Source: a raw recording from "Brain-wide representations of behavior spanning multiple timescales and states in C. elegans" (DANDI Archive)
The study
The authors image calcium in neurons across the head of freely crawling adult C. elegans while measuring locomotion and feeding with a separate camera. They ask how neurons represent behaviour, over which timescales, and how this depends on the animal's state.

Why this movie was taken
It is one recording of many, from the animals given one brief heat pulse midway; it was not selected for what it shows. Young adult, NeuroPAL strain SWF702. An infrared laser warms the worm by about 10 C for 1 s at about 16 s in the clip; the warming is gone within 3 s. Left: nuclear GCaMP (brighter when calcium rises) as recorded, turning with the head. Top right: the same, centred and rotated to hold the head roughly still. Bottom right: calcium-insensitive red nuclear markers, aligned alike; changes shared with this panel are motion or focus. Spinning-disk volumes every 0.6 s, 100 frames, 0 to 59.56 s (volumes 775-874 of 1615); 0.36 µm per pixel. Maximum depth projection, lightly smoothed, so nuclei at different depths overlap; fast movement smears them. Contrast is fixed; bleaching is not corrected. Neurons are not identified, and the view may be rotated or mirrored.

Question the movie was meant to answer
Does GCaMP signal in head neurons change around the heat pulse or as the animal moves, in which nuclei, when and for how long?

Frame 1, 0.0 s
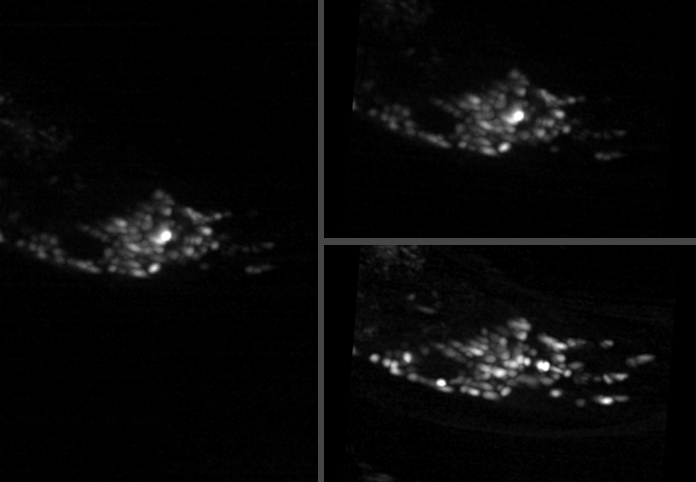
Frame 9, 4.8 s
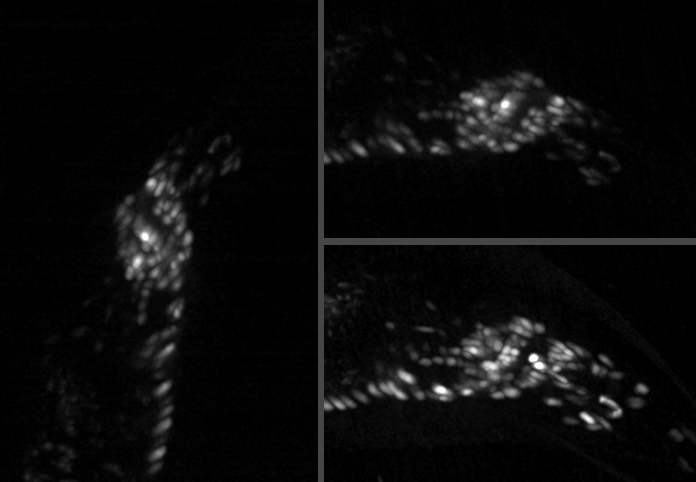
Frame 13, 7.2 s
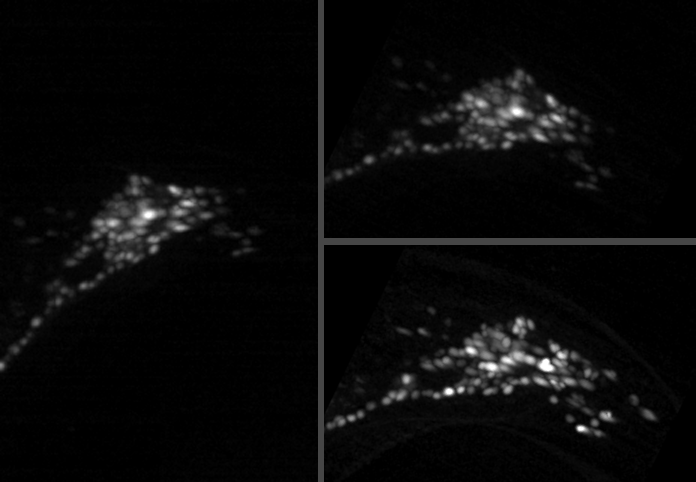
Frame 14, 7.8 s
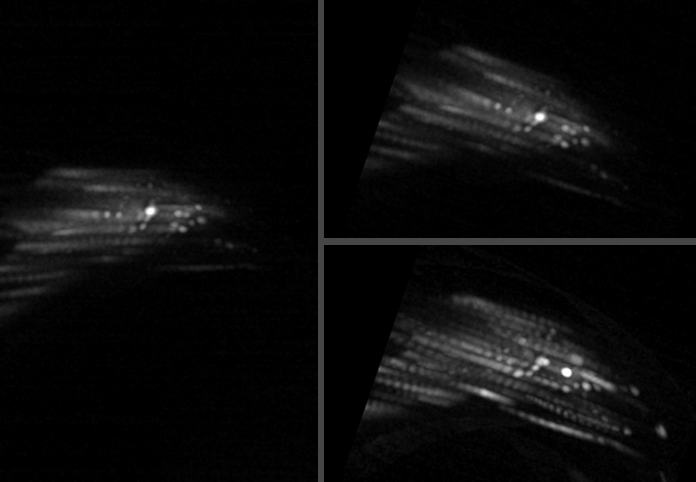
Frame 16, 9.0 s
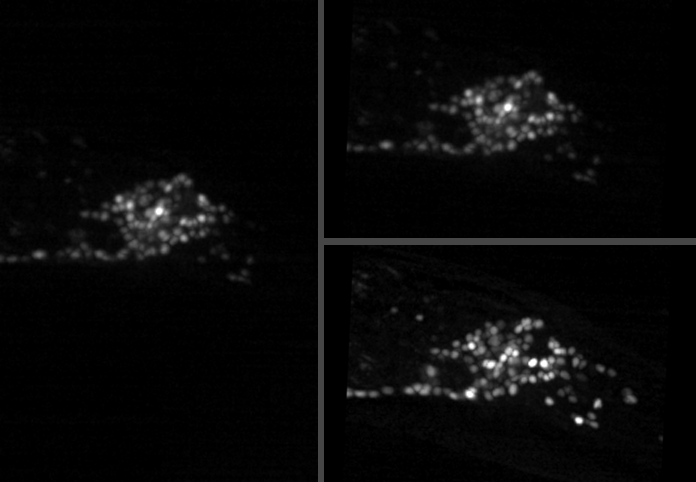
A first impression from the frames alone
The clip may open in the aftermath of an earlier, unseen reversal. Seen: at 0-1 s the deep signal is high and a ventral-edge nucleus is bright, while the rear nucleus does not yet stand out. The ventral-edge cell then fades within about 4 s, the rear cell stands out from about 2.4 s, and the deep signal sinks to about half by 14-15 s. The same three-part sequence follows the heat-evoked reversal: the deep signal is high and fading, and the rear cell returns about 3 s after backing ends. Inference: the worm stopped backing shortly before frame 1. If so, 'no reversal before the pulse' reflects where the clip was cut, and the argument that heat caused the later reversals weakens. The neurons would carry a readable trace of behaviour several seconds old.

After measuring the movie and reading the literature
Worm had probably backed up just before filming
At the start of the clip a worm's brain signals look as they do soon after it stops crawling backward, so it had probably just done so before filming began, but that earlier movement was not recorded here and cannot be checked.

Two tests limit this finding. The velocity before volume 775 is not in the record and the source paper could not be opened, so the earlier reversal was never observed. And when I tried to date nine known reversal endings from the ventral-edge nucleus, the estimates ranged from 0 to 4.2 s for a true lag of 1.5 s. I therefore claim only that backing probably ended within about 5 s before frame 1, at 0.75.

What is seen, in this one worm: a nucleus on the ventral edge starts bright and fades from a GCaMP/red ratio of 0.92 to 0.56 in 4.8 s and 0.38 by 12.6 s. A rear nucleus is dim in frames 1-2 and two to three times brighter by frame 5. The deep signal shrinks too, but it is a clipped doublet and its red also falls, so its loss cannot be given a size.

The 25.9 s ending shows the same events in order: ventral-edge decay with a 4.9 s time constant (5.5 s at the opening) and rear recovery after 2.4-3 s. A similar ventral-edge nucleus rises in long reversals and falls afterwards in all three of five other worms where I could follow it; in two I could not. Its level at frame 1 is not matched in 12 later forward frames here or in 79 in those three worms. Worm 16049377, which also opens moving forward, opens the opposite way.

Other results cut against a firm reading. A seed-free comparison of the ganglion found the frames most like the opening inside reversals, not just after them. In 3 of 10 known endings the signal had already dropped below the threshold when backing stopped. The red-normalised measure failed in one worm. A brief reversal or turn cannot be excluded.

Could the processing have made this? The projection and display ceiling compromise the deep signal. They do not easily explain one nucleus fading while another brightens. Excerpting is the finding itself: the clip is cut so that its preceding behaviour is hidden.

The cause of the fading is untested; indicator kinetics may contribute. The heat argument is only partly right: four of four worms still moving forward at the pulse reversed at 16.2-16.9 s, so the first reversal stays tied to heat, while the later ones never clearly were.

Biologically this is ordinary. AVA calcium is already described as peaking near reversal end and decaying slowly, and sequences around reversal endings are mapped in named neurons. What remains is a caution: this clip's opening should not be used as a quiet baseline.

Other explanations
1. A brief (<1 s) reversal, pause or turn: 0.13. In this clip the level was reached 7.3 and 7.8 s into two reversals, but in the third, starting already raised, within about 3 s (G/R 0.90 at 52.3 s, 1.03 at 53.5 s). A 2.4 s reversal in 16049377 did not raise it (1 of 1). Not excluded.
2. Ventral-edge cell following head posture: 0.06 alone. Correlation with bend -0.02 at 5-16 s, 12 frames including the two bad seeds; the opening posture recurs at 10.8-12 s with ratio about 0.39, and the cell is high with the opposite bend at 25.9 s.
3. Focus, bleaching, projection overlap or display ceiling: 0.04. These do affect the deep signal, but not the opposite changes of the ventral-edge and rear nuclei.
4. Feeding or arousal state: 0.02. Pumping was 2.2/s for the first 12 s while signals fell; no test separates them further.

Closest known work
Nearest: PMC8439659 (passages read; eLife 2021) states, citing 2010-2015 work, that AVA calcium begins at reversal onset, peaks around its end as forward movement starts, then slowly decays. Same time course; differs in being an identified cell. Left as new: only the inference that this one clip begins after an unseen reversal.
PMC13246447 (passages read; Nat Neurosci 2026): neural sequences aligned to reversal endings in identified neurons; SAA oscillations scale up during reversals; SMDV, RMDV and RIV active in turns.
PMC7014571 (passages read; Neuron 2020): SMD calcium peaks at reverse-to-forward transitions.
PMC10836760 (source; could not be opened).
PMC8570696 (passages read): RIM and AVA in reversals; background.

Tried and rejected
Dating the reversal end to 1-2 s before frame 1: withdrawn after leave-one-out failed on 9 endings. Seed-free pattern similarity: not specific to the aftermath. Deep-signal amplitude: clipped. Frames 16-17 were mis-seeded at first (ratios 0.55 and 0.79), dropped in a check, then reseeded to 0.43 and 0.41. Red-normalised window traces in other movies: contaminated by neighbouring red. Rear-cell window in 16049371 rose during the reversal, probably another cell; not counted. 16049379 and 16049390: no match. Sharpness filter flagged none; smeared frames were left out by eye. A guessed PMC id was the wrong paper. No neuron names assigned.

